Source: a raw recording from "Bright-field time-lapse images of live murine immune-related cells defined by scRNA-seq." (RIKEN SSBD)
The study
The depositors filmed single live mouse cells, isolated each with an automated cell picker and profiled it by single-cell RNA sequencing, which gave its type. One set covers three cell lines (T cell, leukemia, hematopoietic progenitor); the other covers primary CD4+ T, CD8+ T and B cells from blood.

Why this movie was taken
It is one recording of many in a collection pairing live-cell images with sequencing-defined types, and was not chosen for any event. It shows one cell assigned to the leukemia line; the three lines were apparently imaged as a mixture (inferred from the file name). Greyscale bright field, one focal plane, Nikon Ti2-E, 20x objective. There is no reporter: brightness is optical contrast and depends on focus. 30 frames, 1 min apart, 0 to 29 min. The field is a 32 x 32 µm crop, enlarged 4x to 0.08 µm per pixel, with fixed contrast and no frames dropped or averaged. The crop appears re-centred on the cell in each frame, so travel across the dish cannot be read, and neighbours or debris may shift with it. No treatment or control is recorded; medium, temperature and substrate are unknown.

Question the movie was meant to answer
What do the shape, outline and internal texture of this cell look like over 29 min, and do they change?

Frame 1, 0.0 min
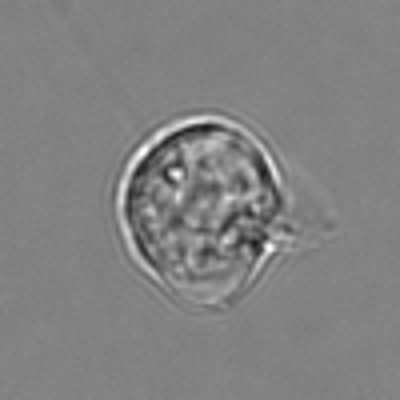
The cell is a living mouse leukemia-line cell that is already polarised at its edge, with a mostly round body pushing out thin protrusions on one side. In blood-lineage cells generally, a contractile actomyosin cortex under the membrane keeps the body rounded, while local actin polymerisation extends flat sheets, and pressure can drive out blebs where the cortex weakens or detaches. Inside, motors and Brownian motion stir vesicles, mitochondria and lipid droplets around a large nucleus.

The body here is about 13 by 16 µm, and its continuous, sharp outline suggests an intact membrane. A faint, tapering fan reaches about 4 µm beyond one flank. It is thin enough to give little contrast, so it is probably an actin-rich lamella or ruffle, though a retracting tail would look similar. At a neighbouring part of the edge, a smooth bulge free of granules could be a broad pseudopod or a bleb. Granular cytoplasm crowds near the fan's base, and one highly refractile granule, possibly a lipid droplet or vesicle, lies on the opposite side. The nuclear border cannot be made out.

With no treatment recorded, the movie probes spontaneous behaviour: whether these protrusions persist, retract or move around the cell, and how the contents rearrange. One frame cannot show direction of movement.

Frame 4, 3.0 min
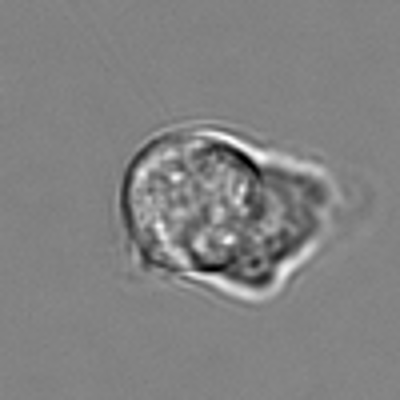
The cell is remodelling its surface within a minute or so, replacing the thin fan with successively different protrusions on the same general side, and its whole body is travelling. By 1 min the fan and smooth bulge had given way to small, knobby projections, perhaps ruffles or blebs. At 2 min the cell had a shallow waist between a narrow, granule-containing lobe and a broad lobe with smoother contents, plus a tapered process. Now a broad, angular protrusion extends about 5 µm from a round body, with a faint veil beyond it.

Such speed fits actin assembly at the protruding edge, with cortical myosin contraction squeezing cytoplasm forward, as in amoeboid leukocytes. Faint background texture slips past the cell, showing that it moved about 4 µm in the first minute, about 12 µm in the second, broadly toward the knobby side, and about 3 µm in the third. Crawling could do this, but passive drift of a loosely attached cell could add to it.

The waist did not progress and the lobes were unequal, which argues against cell division. Granules entered the process, so it is more than a thin actin sheet. The body's rim has lost its bright halo while the protrusion's keeps one, so the two probably lie at different heights. A small stub opposite may be a trailing attachment.

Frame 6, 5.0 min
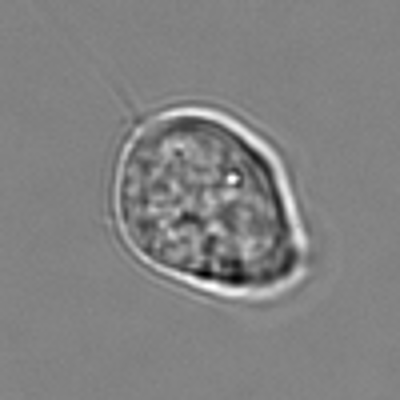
The cell has drawn its broad protrusion back into the body and shifted its shape axis twice within two minutes. By 4 min it was a smooth teardrop about 14 by 17 µm, its single tip on the flank opposite the earlier protrusion. Now the tip has gone and a blunter end points back toward the original side, with a very faint veil beyond it that may be a thin lamella.

Fast reabsorption fits actin disassembly with cortical myosin contraction, and the unstable axis suggests that no front or rear has become fixed. As the tip disappeared, the body shifted about 5 µm away from its side relative to the background, which favours a retracting tail over a new front. A loosely attached cell could also have turned. In-plane turning alone fits poorly, because dark granules lay opposite the tip at 4 min but now border the blunt end.

A fine, straight strand meets the cell opposite the blunt end. It has been there since the start and stayed joined to the same side of the cell while the body moved more than 10 µm over the background, so it belongs to the cell and is not a mark on the dish. It is probably a retraction fibre or membrane tether; neutrophils under flow form tethers about 20 µm long (PMC8230032).

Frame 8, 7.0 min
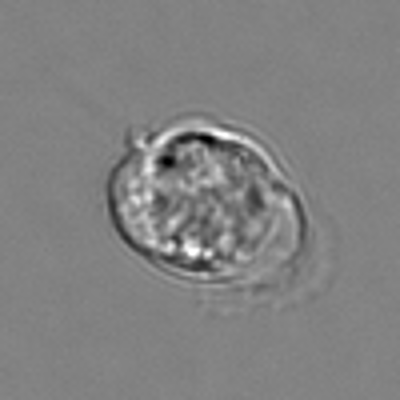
The cell is still building and withdrawing protrusions minute by minute, and it has jumped about 10 µm in the last minute without fixing a front. At 6 min it was a rounded triangle, with a thin process on a flank that had been smooth and no visible veil at the blunt end. By 7 min that process had gone, and the body had moved away from its side, so the process was more likely a trailing attachment than a front. The cell is now an oval of about 13 by 16 µm, with a small knobby stub on one flank and a clear, granule-free lobe opposite, fringed by a faint veil about 2 to 3 µm wide.

The veil is probably a thin, ruffling actin sheet, but it does not lie on the side toward which the cell has just moved. The lobe could be a pseudopod whose dense actin excludes organelles, or a bleb, in which case the arc at its base might be the old cortex. The fine strand meets the cell at the stub, which is therefore probably the strand's base.

Both ends now have dark rims while one flank keeps its bright one, so parts of the cell may have tilted or flattened. The refractile granule can no longer be identified: the new dark spot could be it at another height, or a different organelle.

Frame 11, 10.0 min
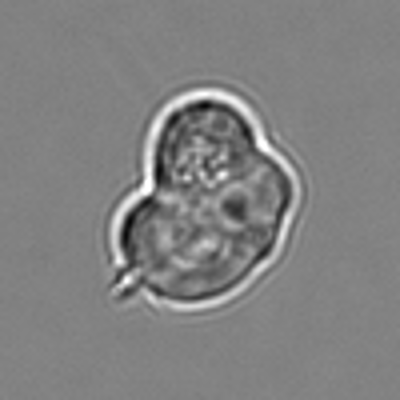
The cell spreads a thin sheet, shifts toward it and then contracts into two unequal lobes, all within minutes, so it still has no lasting front. At 8 min it was a smooth oval with no visible veil or stub. By 9 min a fan reaching about 5 µm wrapped roughly half its edge, including the side that bore the 7 min veil, probably an actin-rich lamella. Now the fan has gone, a 3 µm process remains on the broad lobe, and a bright rim surrounds the whole cell, which suggests it has become thicker or lifted.

Over the last minute the body moved about 7 µm toward the side the fan had occupied, so the fan may have worked as a brief front. Granules that clustered centrally at 9 min now lie in the narrow lobe, which points away from that movement. Cortical myosin contraction could therefore have gathered them into a short-lived, uropod-like rear, although the lobe could equally be a new pseudopod. The waist is still about 9 µm wide and resembles the transient one at 2 min, so division remains unlikely.

A ringed, dark-centred body about 3 µm across in the broad lobe may be a vacuole or macropinosome, or a nucleolus; focus cannot separate these.

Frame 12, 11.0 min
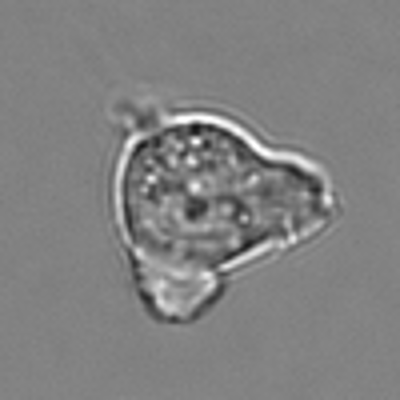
The cell has undone its two-lobed shape within a minute and is now extending several protrusions at once, so competing sites around the cortex still prevent a lasting front. The waist has reopened into a rounded triangle, which further weakens the division reading and fits a brief actomyosin contraction that relaxed, although tilting or turning could contribute.

A broad, tapering lobe with some granules reaches about 5 to 6 µm from one flank, probably a pseudopod filled by flowing cytoplasm. Near the site of the lost 10 min process, a blunt, largely granule-free lobe about 5 µm long could be a pseudopod or bleb; its reversed edge contrast suggests that it lies at another height or is thinner. The fine strand runs into the blurred knob opposite, so the knob is probably the strand's base pulled out of focus, although a ruffle there is possible.

Granules once packed into the narrow lobe have dispersed through the body, so that uropod-like grouping was temporary. A dark central body may be the earlier ringed one, but without a clear ring its identity remains uncertain.

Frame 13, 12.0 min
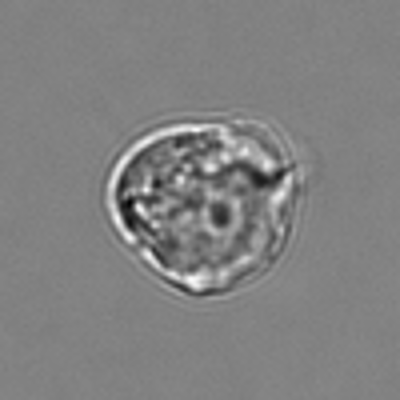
The cell has pulled all three protrusions back into a compact, nearly round body of about 14 by 15 µm, down from about 17 µm across, so none of them became a front. Cortical actomyosin contraction with actin disassembly probably drove this within the minute.

The surface seems to have buckled as it shrank. A dark, wavy crease runs about 7 µm inward from a small notch on the flank that carried the tapering lobe, and a shorter dark cleft lies on the opposite side. These could be folds of excess membrane, or ruffles and collapsed lobes lying over the body; a ruffle closing into a macropinosome is possible, but no closure is visible. A faint second contour beside the crease suggests a thin sheet still hugging the edge.

The dark-centred body has its pale ring again, so it is probably the one seen at 10 min. It sits in smoother contents, with granules mostly to one side, which slightly favours a nucleolus within the nucleus over a vacuole.

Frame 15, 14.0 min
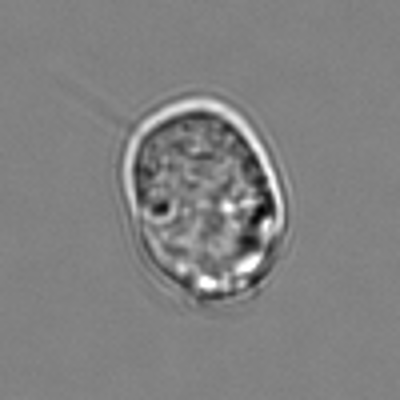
The cell has stretched again and, for two minutes, travelled toward its ruffled end before starting to contract. At 13 min it was about 20 µm long, with a round, granular lobe, a waist about 9 µm wide and a smoother lobe ending in knobby ruffles or small blebs. The body moved about 5 µm in each of these minutes, sideways and then toward the ruffled lobe, while the fine strand stayed on the round, granular end. The smoother lobe therefore behaved like a brief front and the granular end like a tethered rear. The 12 min crease had gone, so it was probably a temporary surface fold.

By 14 min the waist and a thin side process had disappeared, leaving an oval of about 13 by 16 µm. This third reversible waist fits passing cortical contraction and again argues against division. Bright and dark patches crowd the formerly ruffled end beside a faint veil. They may be collapsed ruffles, folded membrane or gathered organelles, while the opposite, smooth end is probably rounded cortex.

A ringed, dark-centred body now sits about 2 µm from a flank. If it is the earlier one, my leaning toward a nucleolus weakens and a vacuole or macropinosome becomes more plausible, although turning could also have shifted it and it was not clearly traceable at 13 min.

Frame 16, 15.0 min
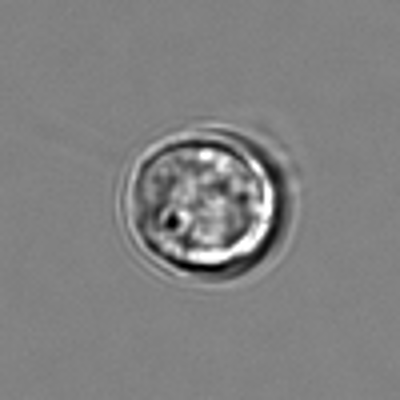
The cell has pulled in its long axis and rounded into a compact body about 12 µm across, from roughly 13 by 16 µm a minute ago. This is its roundest, smallest outline so far. Cortical actomyosin contraction with loss of actin at the protruding end could explain it. As it rounded, the body also moved back about 7 µm, away from the patchy end toward which it had been travelling, so that front was abandoned. Such a fast drop in area more likely means the cell became taller than that it lost volume, although height is not visible.

The patchy end has been replaced by a continuous crescent along one flank, strongest on the side that held the patches. It may be collapsed ruffles smoothed into the cortex, or a thin sheet hugging the edge, but uneven focus of a tilted, rounded cell could also produce it.

The ringed, dark-centred body persists near the same flank, now about 3 µm from the edge. That makes it probably one discrete structure rather than a passing surface fold, and keeps a vacuole or macropinosome plausible, with a lipid droplet also possible.

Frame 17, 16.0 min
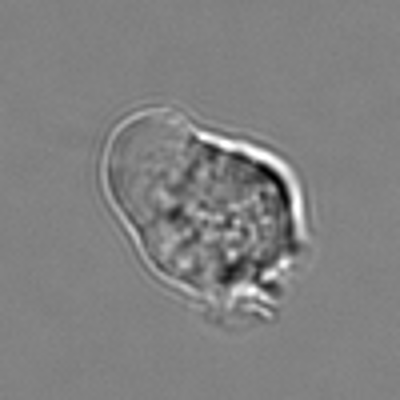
The cell has sprung from its compact state into an elongated, polarised shape of about 19 by 13 µm within a minute, while its body barely moved over the background. Its outline now covers roughly one and a half times the area, too fast for growth, so it has probably flattened; this supports the earlier view that rounding at 15 min hid volume in height.

A smooth, nearly granule-free lobe about 8 µm across bulges from one end. Cortical pressure could have inflated it as a large bleb, or dense actin could be excluding organelles from a broad pseudopod. No arc of old cortex marks its base, where texture fades gradually, which slightly favours a pseudopod. The opposite end is crumpled into folds with a faint veil beyond, either ruffles or a contracting, uropod-like rear. The fine strand still meets the cell on the side of the smooth lobe, but with almost no travel yet, which end leads cannot be told.

Fine granules now fill the body between them. The ringed body is no longer recognisable; a ringless dark spot nearby may be it at another height, so its identity stays open.

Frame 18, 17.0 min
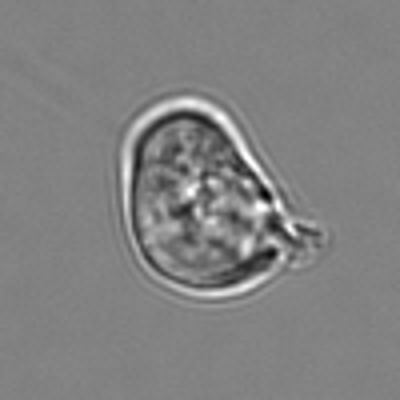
The cell has pulled its smooth lobe back in while keeping its crumpled end, which has narrowed into a small knobby tuft, and it has moved about 7 µm toward that crumpled end. The outline is now a teardrop of about 13 by 16 µm, with granular texture reaching close to the rounded end. A bleb recaptured by new cortex or a collapsing pseudopod could each do this within a minute, so the lobe's identity remains open. A strong bright rim now surrounds almost the whole body, which suggests it has thickened again after flattening at 16 min, although a focus change could contribute.

The tuft, about 3 to 4 µm long, is probably the earlier folds gathered by local actomyosin contraction. Narrow, contracted rears (uropods) are typical of amoeboid leukocytes and can look like this, but the cell travelled with the crumpled end leading and the fine strand trailing from the other side. That favours ruffles or small blebs at a front. A dark wedge beside its base may be folded membrane or cortex. The tuft sits somewhat round the edge from the old folds, so the cell may have turned. The ringed body still cannot be identified.

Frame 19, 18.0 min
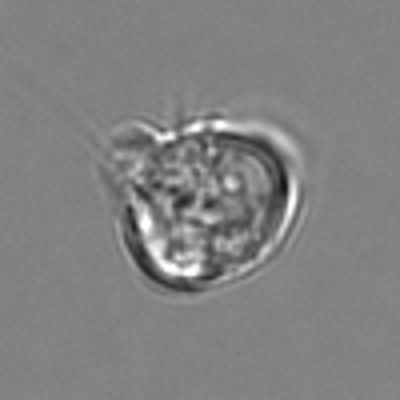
The cell has lost its tuft within a minute and now has a ruffled projection on roughly the opposite flank, where the fine strand joins it. The body meanwhile moved about 3 µm further toward the tuft's old side, away from the new projection. The projection may therefore be the base of the strand, drawn out as the cell pulled away, although new actin assembly there is possible and a large turn of a loosely attached cell could carry the same structure around. Actin and myosin probably dismantled the tuft.

The new projection extends about 3 µm from a broad base, and granular texture reaches that base. Its outer part is ruffled and poorly focused. The body has rounded to about 14 µm. Its lower flank beside the projection has reversed edge contrast, which suggests tilting or a thin, flattened margin.

Granules crowd toward the projection, while the opposite side is smoother and bounded by curved internal contours. These could be the nuclear border, though folded cortex or optical fringes fit too. A bright spot there, about 1 to 1.5 µm across, could be a vesicle, droplet or nucleolus; nothing links it to the earlier ringed body.

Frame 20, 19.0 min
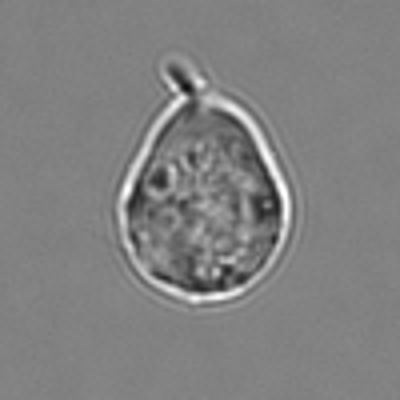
The cell has smoothed its surface and drawn out into a pear of about 14 by 17 µm, tipped by a finger about 3 to 4 µm long with a pinched base. The broad ruffled projection has gone, so this site did not last either, and the fine strand that met it is no longer visible. The strand may have detached, broken or left focus. The finger could be its recoiled base, ruffles drawn together as the cortex tightened, a slender pseudopod, or a narrow-necked bleb. The body moved about 5 µm over this minute, away from the side the strand had occupied, which would suit a released or stretched tether. Cytoplasm beneath the finger is nearly free of granules, which argues against organelles being gathered into a rear there. The reversed edge contrast has given way to an even bright rim, so the body is probably level again.

A ringed, dark-centred body reappears about 3 µm from one flank, resembling the one at 15 min. If it is the same, it persisted while out of focus, which keeps a vacuole, macropinosome or droplet plausible. The curved contours have vanished, weakening my suggestion of a nuclear border.

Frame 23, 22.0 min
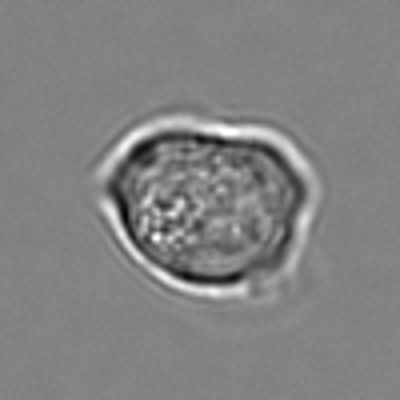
The cell has run through another round of protrusion and retraction without settling on a front. By 20 min the finger had gone, while a sharp, forked spike and a smooth lobe about 5 to 6 µm wide had formed at separate sites on a roughly round body. The ringed body and the bright granules stayed on about the same sides from 19 to 21 min, so the cell probably turned little, and its cortex was dismantling and building protrusions at different places.

Granules lined the lobe's base without entering it, which fits a bleb or an actin-dense pseudopod lying at another height. By 21 min both had been absorbed, probably through cortical contraction. Now the body is angular, about 12 by 16 µm, with a faint veil by a blurred gap in its rim, perhaps a new ruffle.

The ringed body's traceability until 21 min strengthens the case for a discrete vacuole or droplet, though now only a ringless dark patch remains nearby. Granules have gathered on one side, beside smoother contents with curved contours that could be the nuclear border or optical fringes.

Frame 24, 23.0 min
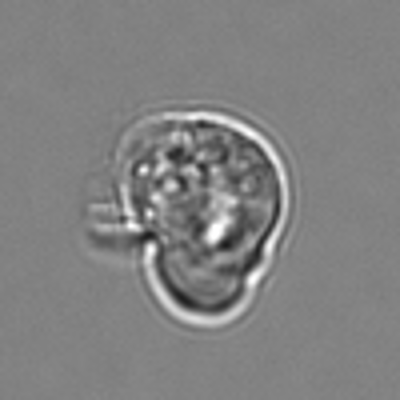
The cell has broken its angular outline within a minute and pushed out a smooth lobe below a waist about 9 µm wide, making it about 13 by 17 µm with another temporary-looking asymmetry. The lobe, about 8 µm across and 6 µm long, lies near the earlier veil and holds almost no granules. Pressure from the contracting cortex could have inflated it as a bleb, or dense actin could be excluding organelles from a pseudopod. No clear arc of old cortex crosses its base, so the choice stays open.

A streaked, blurred process about 4 µm long meets the body at one side of the waist, at another height. The cell moved about 6 µm toward that side during the minute, at right angles to the smooth lobe, so the process is more likely a folded ruffle at a leading side than a trailing remnant. The conspicuous lobe did not set the direction. Above the process, the rim fades into a faint outer contour, probably a thin margin.

Granules have spread from their one-sided cluster through the main body. An elongated bright structure about 2 µm long could be a droplet, vesicle or surface fold. Faint arcs in the lobe run parallel to its edge, so the similar contours at 22 min were more likely optical fringes than a nuclear border.

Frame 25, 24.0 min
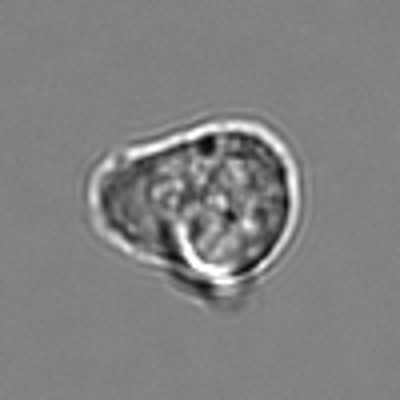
The cell has replaced its smooth lobe with another, about 90° round its edge, where the streaked process and faint margin had been, so still no front persists. The outline is now a pear of about 13 by 16 µm, and the old waist has gone. A simple in-plane turn fits poorly because the blurred process now lies on the other side of the lobe, although the cell could have rolled over. More likely the first lobe was reabsorbed as cortical pressure or actin assembly drove out a second.

A sharp arc about 6 µm long continues the round body's contour into the lobe's base. It could be old cortex left behind by a bleb, which modestly favours blebbing here, but a cleft or the body's edge overlapping a lower lobe would look similar. The arc spans only part of the base, and granules approach the lobe beyond its end, so the neck is probably open.

The elongated bright structure is no longer recognisable, making a passing fold likelier than a droplet, though it may have left focus. A dark spot under the cortex could be a vesicle or droplet.

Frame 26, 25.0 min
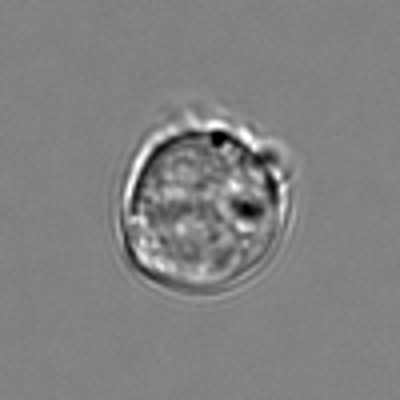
The cell has absorbed its second smooth lobe within a minute and rounded to about 13 µm, while small protrusions form on flanks that were smooth, so there is still no lasting front. The blurred process has also gone. Cortical actomyosin contraction probably drew the lobe in. The sharp arc disappeared with it, as expected for either old cortex being dismantled in a bleb or a body edge that had overlapped the lobe, so my slight leaning toward blebbing gains no support.

A rounded bud about 2 to 3 µm across now sits on one flank, probably a small bleb or curled ruffle, with a faint veil beyond the neighbouring edge that fits a thin actin sheet. The opposite rim has reversed contrast, suggesting tilt or a thinner margin.

The dark spot under the cortex has kept its place, which favours a discrete vesicle or droplet and little in-plane turning. A larger dark body, about 2.5 µm long and flanked by bright patches, may be the earlier vacuole-like structure back in focus, a surface fold, or a different organelle.

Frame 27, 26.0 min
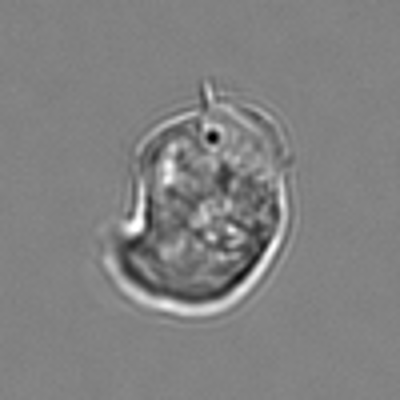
The cell has re-extended from its rounded state within a minute, to about 13 by 17 µm, pushing a hooked lobe sideways from one end while its opposite end swells outward. The hook reaches about 3 µm beyond the flank and ends in a sharp notch. Actin-driven spreading of a pseudopod could form it, as could pressure-driven bulging beside a contracted band of cortex. The 25 min bud has nearly gone, leaving only a tiny edge mark.

A spike about 2 µm long stands where two shallow bulges meet at the swollen end, so it may be pinched membrane, although a filopodium or retraction fibre would look similar. An inner line there could be old cortex or an overlapping edge.

The spot once under the cortex now lies about 2.5 µm inside as a sharp, ringed dot about 1 µm across, probably a vesicle or droplet left behind as the edge advanced. The larger dark body is no longer recognisable, so a fold becomes likelier, though defocus is possible. Rim contrast has swapped between ends, which suggests tilting or a height change.

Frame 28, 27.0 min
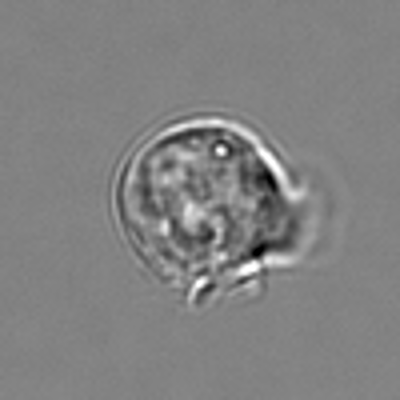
The cell has withdrawn both the hooked lobe and the spike within a minute, and its body has rounded to about 13 to 14 µm while new protrusions form elsewhere, so there is still no lasting front. Actomyosin contraction probably smoothed the spiked end. The end that was broad and smooth now carries two small, sharp-edged flaps about 2 to 3 µm long, perhaps ruffles or membrane folded up as the hook collapsed, though small blebs could look similar.

On the adjoining flank, a blurred lobe emerges through a neck about 6 µm wide. Cortical pressure could be inflating a bleb, or actin could be driving a pseudopod; its soft edge and faint outer contour suggest that it lies at another height.

The ringed dot stays about 2 µm inside the same end but is now bright with a dark ring. If it is the same vesicle or droplet, it probably crossed the focal plane as the cell changed height or tilted. Its retained position argues against a large in-plane turn, favouring local remodelling of the edge.

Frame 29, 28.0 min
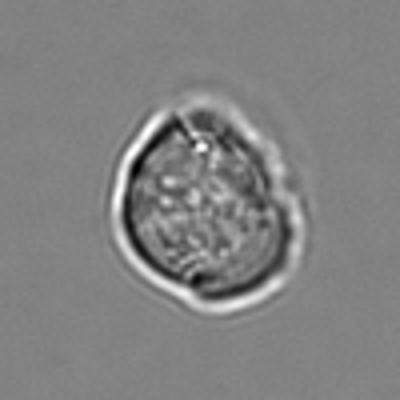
The cell has taken its blurred lobe and two sharp flaps back into the body within a minute and bulged a soft-edged cap from the opposite end, so again no front has persisted. The body now measures about 14 by 17 µm. Actomyosin contraction probably drew in the old protrusions. A shallow notch with a dark spot and fine parallel lines inside it lies near the former flaps, perhaps membrane folded as they collapsed, although optical fringes could look similar.

A sharp crease about 3 µm long runs inward from the rim beside the cap to the bright dot. It may be a membrane fold, or old cortex at the base of a bleb, but an overlapping lobe would also fit. The dot remains near the same end and now lies behind the cap, which supports a persistent vesicle or droplet and local outgrowth rather than a large in-plane turn. The adjoining flank has a doubled, blurred margin, probably a thin ruffle or part of the lobe at another height.

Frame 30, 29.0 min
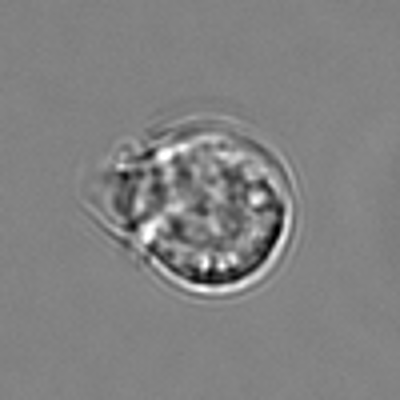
The cell has absorbed its soft-edged cap, crease and notch within a minute and drawn into a rounder body about 12 to 13 µm across, while pushing a new process from a flank that was smooth. The process reaches about 5 µm, with granular or folded contents near its base and a faint, straight-sided veil beyond. The body moved about 5 µm broadly toward this side during the minute, which favours a pseudopod tipped by a thin actin sheet over a collapsing tail. Bright patches on both sides of its neck, about 6 µm apart, may be cortex or membrane folded by local actomyosin contraction. A 2 µm bud beside it is probably a small bleb or curled ruffle.

A bright body about 1.5 µm across now lies near the opposite flank. It looks larger than the 28 min dot and is elsewhere, so I cannot link them without a turn or a focus change.

Over 29 min the cell repeatedly changed shape within a minute, without completing division or fixing a front. It also moved, covering about 130 µm of back-and-forth path for a net shift of about 29 µm relative to the background, although passive drift may account for part of this.

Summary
In blood cells generally, actin assembly extends sheets and pseudopods, while actomyosin contraction withdraws protrusions, rounds the body and can drive out blebs. This leukemia-line cell probably used the same machinery, though no molecule was labelled. It began as a round body with a thin fan (0 min), which was replaced by 1 min. It then cycled between extension and rounding: a fan wrapped half its edge at 9 min, three protrusions coexisted at 11 min, and all were absorbed by 12 min. It stretched to about 20 µm at 13 min, compacted to 12 µm at 15 min and re-extended to 19 µm at 16 min. A tuft (17 min) gave way to an opposite projection (18 min), and smooth lobes followed at 23 and 24 min. At 29 min it was rounding again while pushing out a new process. Transient waists reopened each time, so it did not divide, and no front lasted more than a few minutes. Background texture sliding past the cell shows that it also travelled, about 4.5 µm per minute on average and up to 12 µm in one minute, with a path of about 130 µm but a net shift of only 29 µm. A fine strand joined it to something beyond the field until 18 min.

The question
The movie answers this largely for the outline and only partly for the contents. Outer shape and outline clearly change: the cell alternates between compact (12, 15 min), teardrop or pear (4, 17, 19, 24 min), two-lobed (10, 13 min) and multi-lobed (11 min) forms. Its outline switches between smooth cortex and veils, folds, spikes or buds (0, 9, 17, 20, 29 min). The outline stays largely continuous, with no sign of lysis. Internal texture is granular throughout, with granules gathering (10 min), dispersing (11 min) and often missing from lobes (16, 23 min). Much of the texture change cannot be separated from tilt or focus, and the nucleus was never identified. One-minute sampling misses faster events. Re-centring hides travel at first sight, but the background recovers it.

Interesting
1. The cell makes protrusions and moves but keeps no front. It sometimes advanced toward its ruffled or fan-bearing side (9 to 10, 13 to 14, 16 to 17 min), then reversed, and overall the side that stuck out most did not predict the next move. Competing actin sites without a stabilising cue or adhesion could explain this; passive drift or rolling may contribute. Another cell of the same line kept one rounded pole for its whole 29 min recording, so this instability is not a fixed trait of the line. Swimming *Dictyostelium* shows that pseudopod cycles can move cells without firm attachment (PMC3212573). Image labelled actin and myosin every few seconds, with and without chemoattractant or adhesive ligand.

2. Smooth lobes often exclude granules, and one at 24 min had an arc across part of its base. They could be blebs leaving old cortex behind, or actin-dense pseudopods. I am undecided. Membrane and actin reporters would separate them, since new blebs fill with actin-free cytoplasm before the cortex re-forms (PMC9337749); myosin inhibition should reduce blebs.

3. The projected area grew about one and a half times between 15 and 16 min, and waists near 9 µm wide recurred at 10, 13 and 23 min. Flattening probably explains the area; the nucleus might limit waist width, which is speculative. Fast three-dimensional imaging with membrane and nuclear dyes would test both.

4. The strand pivoted as the cell travelled, as if its far end were fixed roughly 20 to 36 µm from the cell centre. It is probably a retraction fibre or membrane tether. Several large jumps (1 to 2, 6 to 7, 14 to 15 min) brought the cell nearer that point, so recoil may have helped, but this is a guess. Cutting the strand with a laser, or labelling membrane and actin, would test it.

